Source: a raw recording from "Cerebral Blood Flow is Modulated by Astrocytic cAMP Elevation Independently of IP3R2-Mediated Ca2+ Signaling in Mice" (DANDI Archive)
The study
The authors ask whether a rise in astrocyte cAMP changes the diameter of brain blood vessels, and whether that needs calcium release through IP3R2. bPAC, a bacterial enzyme that makes cAMP under blue light, was expressed in mouse cortical astrocytes by AAV.

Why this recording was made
It is one of many one-photon recordings of IP3R2 knockout and wild-type mice given the same light pulse; it was not chosen for what it shows. This is an awake male knockout, about 15 weeks old, with somatosensory cortex seen from above. Left: fluorescence of Pink Flamindo in astrocytes (brighter when cAMP rises); vessels are dark and single cells are not resolved. Right: smoothed change from the first 18 s, -12.2% (black) to +12.2% (white), mid-grey meaning none. Blue light is on from 18.9 to 19.9 s; the even flash then is light leak. The clip runs 0 to 119.2 s, 150 frames about 0.8 s apart, each averaging four raw frames (5 Hz), and is an excerpt of a longer recording. Blood volume, movement and bleaching also change brightness; motion and bleaching are not corrected. Scale not recorded.

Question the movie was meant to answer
Does the astrocyte cAMP signal, or the appearance of the vessels, change after the blue-light pulse in a mouse lacking IP3R2, and if so when, where and for how long?

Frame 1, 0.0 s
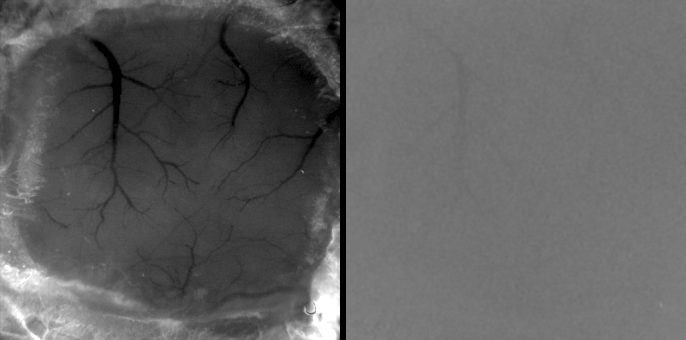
Astrocytes fill the cortex beneath this window and wrap their endfeet around its vessels, placing them between neurons and the blood supply. Their Pink Flamindo supplies the diffuse glow across the cortex, pooled from many cells, while the branching surface vessels look dark because they lack the sensor and haemoglobin absorbs light. I cannot securely tell arteries from veins here.

Vessel diameter is set by the contractile tone of mural cells, which neurons, endothelium and astrocytes can all influence. In other work, astrocyte calcium release, largely through IP3R2, has been linked to vessel tone, though its importance is disputed. Here bPAC will make cAMP directly inside astrocytes under blue light, bypassing receptors. Because this mouse lacks IP3R2, any vascular response would have to arise without that calcium release route.

For now the system is at rest, before the pulse. The change map is almost uniformly mid-grey, so astrocyte cAMP sits close to its baseline average across the cortex. The large vessel trunk and some branches are faintly darker than that average, perhaps because they hold slightly more blood in this awake animal, although small brain movement could do the same. These spontaneous fluctuations set the background against which a response must be judged.

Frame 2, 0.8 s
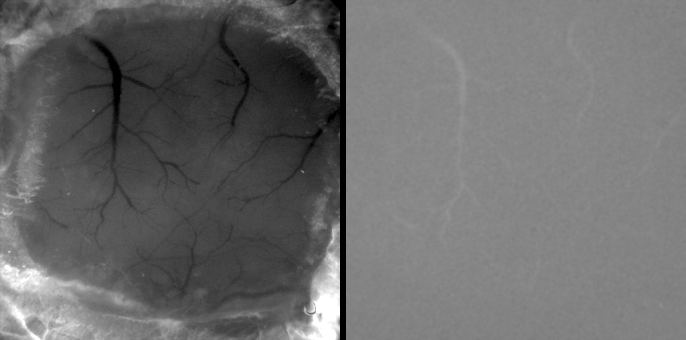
Astrocytes and vessels are probably still at rest, about 18 s before bPAC is activated. The cortex shifts from slightly below its baseline average to slightly above it, evenly and within one frame, and the bone and dura around it shift the same way. Receptor-driven cAMP synthesis would be expected to build more gradually, unevenly and only in the brain, so I would not read this as an astrocyte cAMP rise.

The vessels reverse too: the large trunk, its branches and neighbouring trees go from faintly darker than the surrounding tissue to faintly brighter, while their width stays the same within about 1%. Added stray light would be a larger fraction of a dark vessel's signal, but for a change this small it would alter the vessels far less than is seen. A brief brain-wide drop in blood content, with less haemoglobin absorbing light in every tree at once, fits better, on top of a small flicker in illumination. A vascular response after the pulse will therefore need to outlast this flicker or show as a real change in vessel width.

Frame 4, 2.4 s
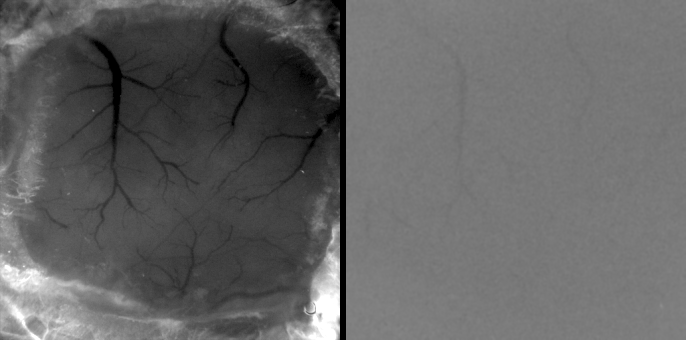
Astrocytes and vessels still show no sign of leaving rest: within 1.6 s the whole cortex slips from slightly above its baseline average, through it, to slightly below, and the separate vessel trees go from faintly bright to faintly dark along with it. The vessels keep the same calibre and branching in the fluorescence view, so I see no evidence that mural cells have relaxed or constricted.

A real fall in astrocyte cAMP would need phosphodiesterases to clear it equally across millimetres of cortex, and would not by itself make sensor-free vessel lumens change most. The repeated reversal, with tissue and all the vessel trees moving together, strengthens the case for brief brain-wide swings in blood content, perhaps with breathing or arousal, since extra haemoglobin dims tissue and darkens vessels more. The surrounding bone dims a little too, so illumination probably also flickers. Resting cAMP is therefore best judged from the average over many frames.

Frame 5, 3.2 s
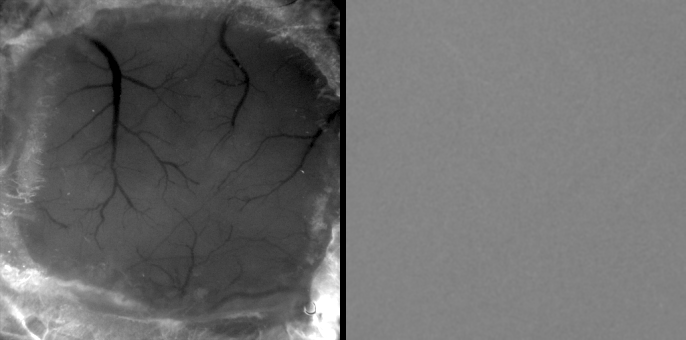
Astrocytes and vessels still appear to be at rest, nearly 16 s before bPAC is activated. The cortex moves evenly from slightly below its baseline average to slightly above it within 0.8 s, and the vessel trees that looked faintly dark now almost disappear into the tissue on the change map. Their width and branching stay the same in the fluorescence view, so mural-cell tone has not visibly changed.

Smooth muscle usually takes a second or more to dilate and several seconds to recover, so such a fast, simultaneous return in separate trees argues against active vasomotion and fits a passive swing in blood content. Vessels now share nearly the same fractional change as tissue, with only a trace of extra brightness along the upper trunk. The bone around the window brightens by about as much, so a small change in excitation light probably contributes too. None of this points to a rise in astrocyte cAMP.

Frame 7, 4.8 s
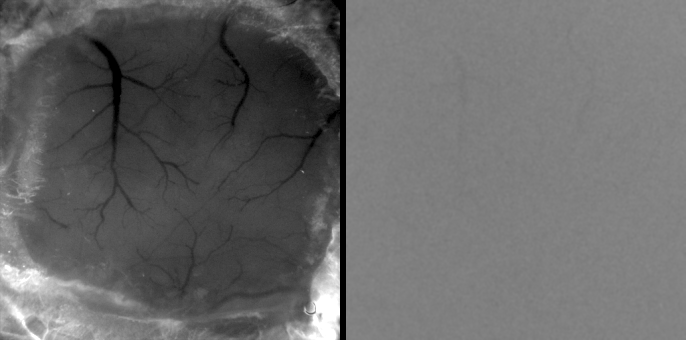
Astrocytes and vessels remain at rest, with 14 s to go before bPAC is activated. Astrocyte cAMP shows no localised rise or fall: the cortex only settles back from slightly above to about its baseline average, within the range of the earlier flicker.

The large trunk becomes faintly darker than the tissue, first as a trace at 4.0 s and then more clearly, with its upper side branches and the neighbouring tree joining by 4.8 s. The trunk's trace appears before the tissue dims, so a shared light offset may not explain all of it. Slightly more blood in these vessels or a tiny brain shift, both common in an awake mouse, could contribute. Vessel width in the fluorescence view does not visibly change, so I would not call this dilation. Faint vessel outlines evidently come and go without stimulation.

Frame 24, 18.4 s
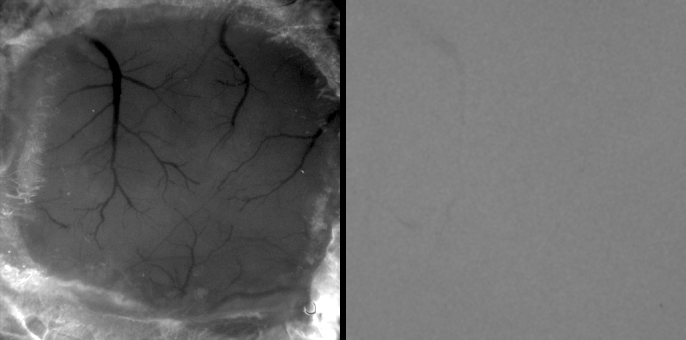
Astrocytes reach the end of the baseline period with no sustained change in cAMP: half a second before bPAC is activated, the cortex is again near its average, having varied only slightly and evenly.

The large vessel tree fluctuates more than before. Its trunk and distal branches are faintly dark at 14.4 s, bright at 16.0 and 16.8 s, nearly invisible at 17.6 s and faintly dark again now. Other trees take a smaller part, and at 16.0 s the vessels brighten without the surrounding tissue, so a brain-wide swing in blood content cannot explain all of this episode. The upper trunk then brightens along one edge and dims along the other, the sign of a slight sideways shift, and a small separate vessel nearby changes too. That suggests a regional cause, probably brief brain movement or tilt. A short dip in blood content may add to it, but the loss within 0.8 s is fast for mural-cell relaxation, and there is no lasting change in vessel width.

Vessels can therefore brighten before any light pulse, so a real response must last longer.

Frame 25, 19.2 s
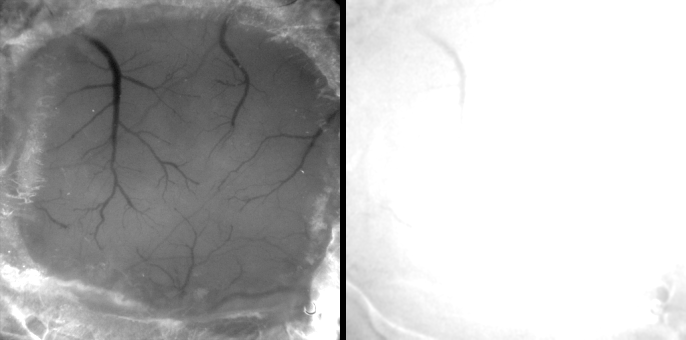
Astrocytes are now under blue light, which should switch bPAC on. In other work, its flavin-binding domain responds almost at once, the cyclase makes cAMP from ATP, and activity takes several seconds or more to decay in the dark. cAMP could therefore keep accumulating after this one-second pulse.

That cAMP cannot be read yet. The cortex jumps beyond the top of the change scale within one frame, as leaked light would cause, hiding any early Pink Flamindo rise.

The large trunk brightens less than the tissue around it. A uniform light offset would do the opposite, so much of the extra light probably comes from blue-excited tissue or scatter, with haemoglobin absorbing it strongly in the vessel. The side of the window beside this trunk also brightens less, so its astrocytes may receive a weaker dose. Vessel width does not visibly change, and mural cells would hardly have had time to respond.

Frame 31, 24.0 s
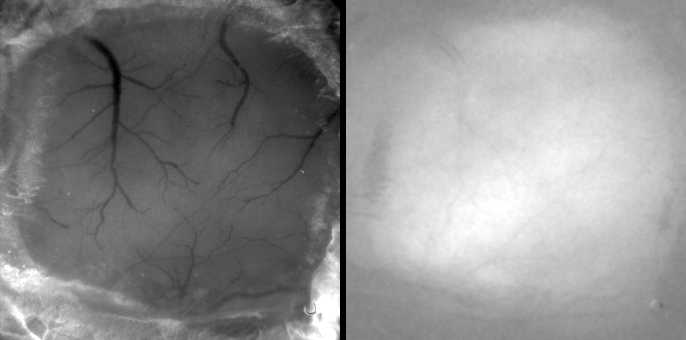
Astrocytes probably now hold raised cAMP: the Pink Flamindo signal stays clearly above baseline for about 4 s after the blue light ends, at about 11% in the lower-central cortex, far outlasting the leak and exceeding the earlier flicker. It fades toward the window margins, including beside the large trunk, consistent with the uneven light dose I suggested.

The rise is already near its maximum at 20.0 s, stays high to 21.6 s, then eases slightly. Bone at the margins also starts raised by several percent and falls to about 1 to 2% by 23.2 s, so part of the first signal is not astrocyte cAMP. In cultured cells blue light alone barely changed Pink Flamindo (PMC5544736), which favours bPAC for the lasting part, but a bPAC-free control would still be needed here.

Vessels respond in two steps. The trunk, its branches and its neighbour brighten to 21.6 s, when the trunk also narrows by about 4% and shifts slightly, so a brief constriction, movement or both is likely. They then darken, and by 24.0 s the upper trunk shows paired dark lines, one along each wall. Sideways movement would make one edge bright and the other dark; darkening on both sides is what widening gives, so mural cells may be starting to relax.

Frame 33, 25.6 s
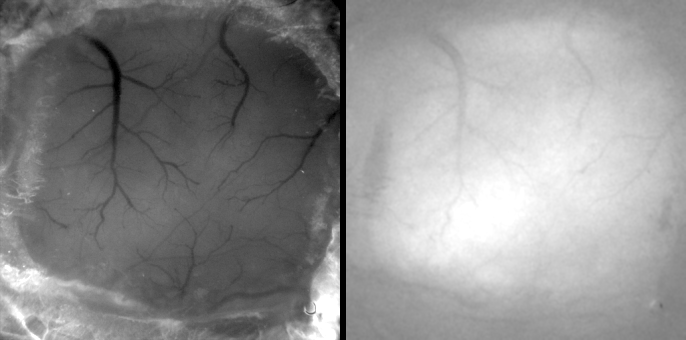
Astrocytes probably still hold raised cAMP nearly 6 s after the light pulse. Pink Flamindo brightens again in the lower-central cortex, reaching the top of the scale by 24.8 s and staying high at 25.6 s, while the margins remain lower. A red protein simply relaxing after blue light should only fade, so this second rise favours bPAC still making cAMP faster than phosphodiesterases clear it. Part of the step is no larger than the baseline flicker, so I treat that as modest support.

Vessels in separate trees now absorb more light and are probably dilating. The large trunk, its branches, the two trees on the far side and, more weakly, the lowest tree all brighten less than the tissue, and their dark outlines average about 2% wider than before the pulse, most at the upper trunk (3 to 4%). Defocus would widen them but make them paler, and brighter tissue alone should have done this at 20 to 22 s, when the sensor was already high but the trunk was narrower. Mural-cell relaxation downstream of astrocyte cAMP fits this delay of several seconds. Blue light alone can also relax arterioles (PMC5290324), so the cause stays open.

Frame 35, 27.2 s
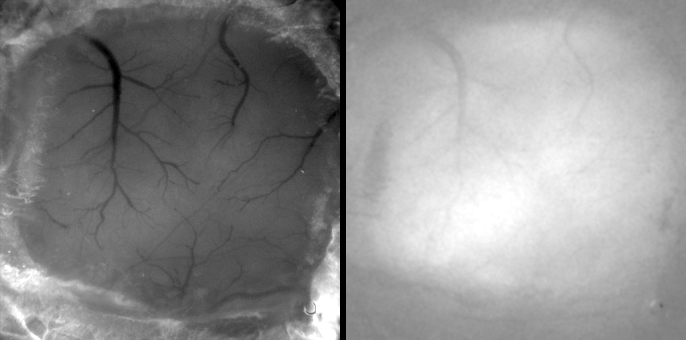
Astrocytes appear to hold cAMP near a plateau more than 7 s after the pulse. Pink Flamindo stays near the top of the scale in the lower-central cortex, with only a slight easing at its core and a slightly different spread, within the earlier flicker. bPAC synthesis and phosphodiesterase breakdown are probably close to balance, although slow sensor kinetics could also flatten the signal.

The vessels probably remain dilated. On the change map the large trunk's distal branches and the tree at the far margin fade by 27.2 s, while the upper trunk and its neighbouring tree still brighten less than the tissue. Yet vessel width does not fall back: averaged over the trees it is now about 2.5% above its resting value, far outside the baseline scatter, and extra absorption persists in every tree. The fading is therefore more likely a flicker in blood content riding on a sustained widening than the end of a response. The change is too small to see by eye in the fluorescence view, and brightening tissue around sensor-free lumens may exaggerate it slightly.

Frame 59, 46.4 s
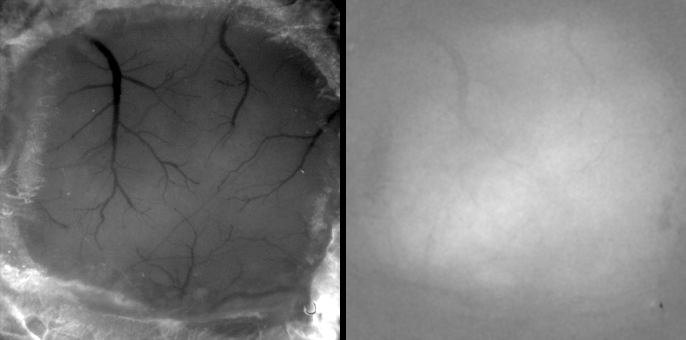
Astrocytes now appear to be clearing cAMP: about 26 s after the pulse, Pink Flamindo has fallen from near the top of the scale but stays clearly above baseline across much of the cortex. Probably bPAC has largely returned to its dark state, so phosphodiesterases now outpace synthesis, although bleaching or a slow rise in tissue blood volume could add to the fall. The remaining signal is highest in the lower-central cortex and a band running toward the far side, and lower around the large trunk, as expected if those astrocytes received less light.

The vessels are recovering in step with the sensor. Their mean width stays about 2% above rest to 30 s and has eased to roughly 0.5 to 1% by now, with the upper trunk still the widest, and they still absorb slightly more light than before the pulse. Their outlines almost vanish at 41.6 and 44.8 s but stand out at 43.2 and 45.6 s, too fast for repeated mural-cell dilation and recovery; those swings resemble the resting flicker, probably of blood content or movement, and ride on the slower decline. Together this fits a small dilation that fades as astrocyte cAMP is cleared.

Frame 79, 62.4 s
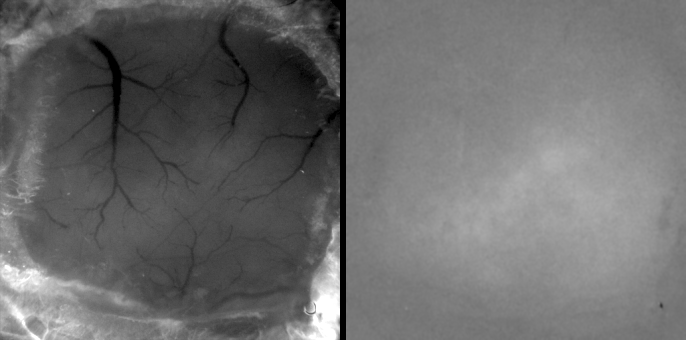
Astrocytes have probably cleared most of the light-evoked cAMP: about 42 s after the pulse, Pink Flamindo is back near baseline across the outer cortex and around the large trunk. Much of this fall had already happened by 57.6 s, and it is steady across neighbouring frames, so it exceeds flicker. Phosphodiesterase breakdown fits this timescale, although uncorrected bleaching could make recovery look more complete than it is.

A weak band persists from the lower-central cortex toward the far side, now brightest at its far end rather than in the earlier lower-central peak. Clearance is therefore not simply proportional everywhere; astrocytes may differ in bPAC, sensor or phosphodiesterase levels, or local blood volume and bleaching may differ.

Vessels have lost their widening: on average they return to resting width at about 54 s and are now about 1% narrower, with the middle trunk and lower neighbouring tree narrowing most. Mural cells have probably regained, or slightly overshot, their resting tone as cAMP fell. Several trees also brighten together around 59.2 s, with some tissue brightening, and largely fade by 60.8 s. That flicker is too fast to read as constriction, and a brief dip in blood content or a focus shift could explain it.

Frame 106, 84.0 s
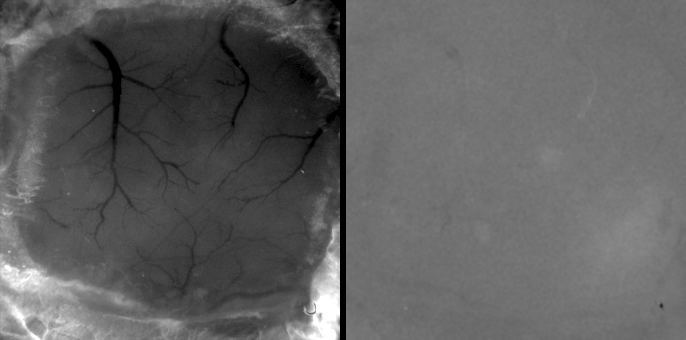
Astrocytes have probably cleared nearly all the light-evoked cAMP by 64 s after the pulse. The Pink Flamindo band seen at 62.4 s is gone, and most of the cortex now sits at or slightly below baseline. Uncorrected bleaching or more blood in the tissue could cause that undershoot, so I would not read it as cAMP falling below rest.

Two compact spots, at the band's former far end and in the lower-central cortex, and a broad patch near the lower far margin stay brighter than their surroundings across neighbouring frames. Astrocytes there may express more bPAC or clear cAMP more slowly, but uneven bleaching or blood volume would look similar.

Most vessels only flicker around a width about 1% below rest: the large trunk is bright at 79.2 and 81.6 s but nearly invisible at 80.0 and 82.4 s. The lower stretch of the neighbouring tree behaves differently. It stays faintly bright throughout and has slowly become about 4% narrower than before the pulse, which fits a lasting local constriction with less blood rather than brain drift, since the vessel has not shifted. Its cause is unclear.

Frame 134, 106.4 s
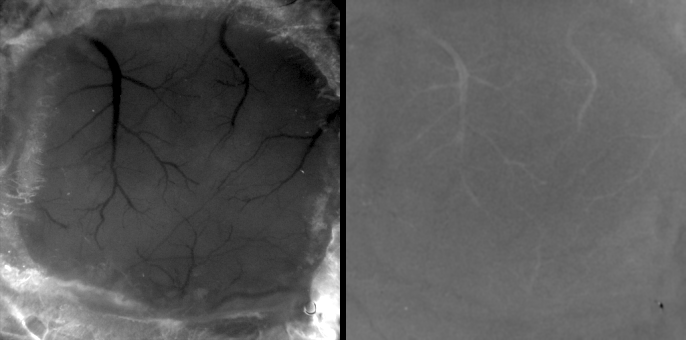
Astrocyte cAMP has probably returned to rest by about 87 s after the pulse: the two compact spots are gone, the patch near the lower far margin has faded almost completely, and the cortex sits slightly below baseline, where bleaching could hold it. The late spots therefore did not mark lasting cAMP production.

The vessels lose absorption together twice. All the main trees are bright from 97.6 to 100.0 s, the large trunk is faintly dark at 101.6 s, then all brighten progressively to 104.8 s and remain bright now, even as the tissue dims. A uniform light offset cannot explain that split. At the 104.8 s peak the trunk is about 4 to 5% narrower than 3 s before and shifts slightly sideways, as it did at 21.6 s; it has largely recovered its width now although it is still pale. A brief constriction or loss of blood during a movement or arousal fits best, but movement itself distorts the trunk's edges, and the two trees on the far side narrow little. Coming after cAMP has faded, this is probably spontaneous rather than a delayed response to bPAC.

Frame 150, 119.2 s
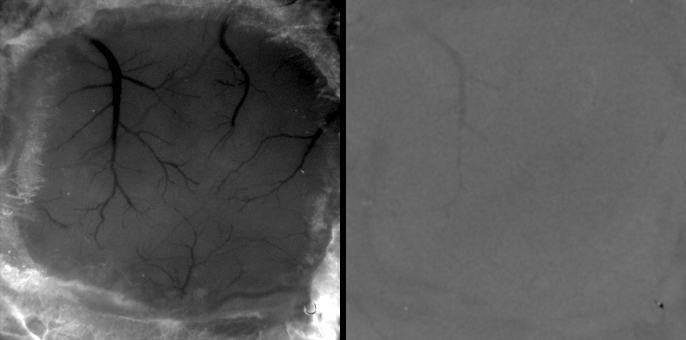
Astrocyte cAMP has settled at what is probably its resting level: a minute and a half after the pulse Pink Flamindo is even across the cortex and stays slightly below baseline, like the bone and dura around it, as bleaching would leave it, with no late second rise.

The coherent vessel brightening at 106.4 s has mostly gone by 114.4 s, so it was transient. The large trunk and its branches then brighten at 116.8 and 117.6 s, fade, and turn faintly dark by 119.2 s, while the neighbouring tree stays weakly bright until it nearly vanishes at the end. Spontaneous blood-volume swings or brain movement could do this; average vessel width is within about 1% of rest.

Overall, the pulse was followed by a sensor rise lasting tens of seconds, probably cAMP made by bPAC without needing IP3R2. The vessels probably dilated with it, by about 2% on average from roughly 24 to 50 s, after a brief narrowing. Vascular relaxation therefore may not need IP3R2 either, but light alone can dilate arterioles (PMC5290324), and one knockout without a bPAC-free comparison cannot settle the cause.

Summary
Astrocytes wrap cortical vessels and can influence mural-cell tone; here bPAC lets blue light make cAMP inside them directly, bypassing receptors, and Pink Flamindo reports it. Before the pulse, the cortex only flickered evenly around baseline, and vessel contrast swung with it, probably with blood content. Light leak hid any sensor rise during the pulse (18.9 to 19.9 s). Afterwards Pink Flamindo stayed high, eased slightly by about 23 s, brightened again by 24.8 s and held near the top of the scale into the mid-30s in lower-central cortex. bPAC probably kept making cAMP after the light ended, until phosphodiesterases outpaced it. The signal was falling at 46.4 s, survived as a weak band at 62.4 s, and was near baseline by about 75 to 80 s in the kymograph. It ended slightly below, as bleaching would leave it. Vessels, dark because they lack sensor and haemoglobin absorbs light, narrowed briefly at 21.6 s, then became about 2% wider and absorbed more light from about 24 s, returning to resting width near 54 s.

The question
Yes, probably for both. The astrocyte sensor signal clearly rises: it is visible from 20.0 s, strongest in lower-central cortex, weaker at the margins and beside the large trunk, and lasts roughly 55 to 60 s (24.0, 46.4 and 62.4 s, and the kymograph). It is probably cAMP, so bPAC signalling does not appear to need IP3R2; blue light alone barely changed the sensor in cultured cells (PMC5544736), but a bPAC-free control is needed here. Vessels also change: after a brief narrowing of the large trunk, several separate trees widen together, by 2.6% on average at 27.2 s and most at the upper trunk (3 to 4%), and ease back by about 54 s. This is small, hard to see by eye, and overlaid by faster flicker, and brightening tissue may exaggerate it. If real, the dilation does not need IP3R2, but blue light by itself can relax arterioles (PMC5290324), and this movie cannot show whether its size is normal.

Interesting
First, the vessels' widening lags the sensor: at 20 to 22 s the sensor is already high while the trunk is narrower, and widening follows at 24 to 27 s. Mural cells may relax downstream of astrocyte cAMP, after a startle-like constriction or movement. Confidence is moderate; test with two-photon diameter of identified arteries and veins and light-only controls.

Second, Pink Flamindo rises again about 5 s after the pulse and then plateaus. bPAC's slow dark decay could briefly balance phosphodiesterases, though flicker and changing blood content contribute. Confidence is moderate; test with sensor-only and inactive-bPAC controls, varied pulse lengths and a phosphodiesterase inhibitor. The last elevated band (62.4 s) peaks toward the far side, not at the earlier lower-central peak, so astrocytes may differ regionally in bPAC expression or cAMP clearance, but uneven bleaching or blood volume could mimic this.

Third, all the main vessel trees brighten progressively from about 101.6 to 104.8 s, when the trunk narrows by 4 to 5% and shifts slightly, while tissue finally dims. The pattern resembles 21.6 s, so both may be movement- or arousal-linked losses of vessel blood. Confidence in a vascular cause is low to moderate; record pupil, whisking and locomotion, and check whether it recurs without light.

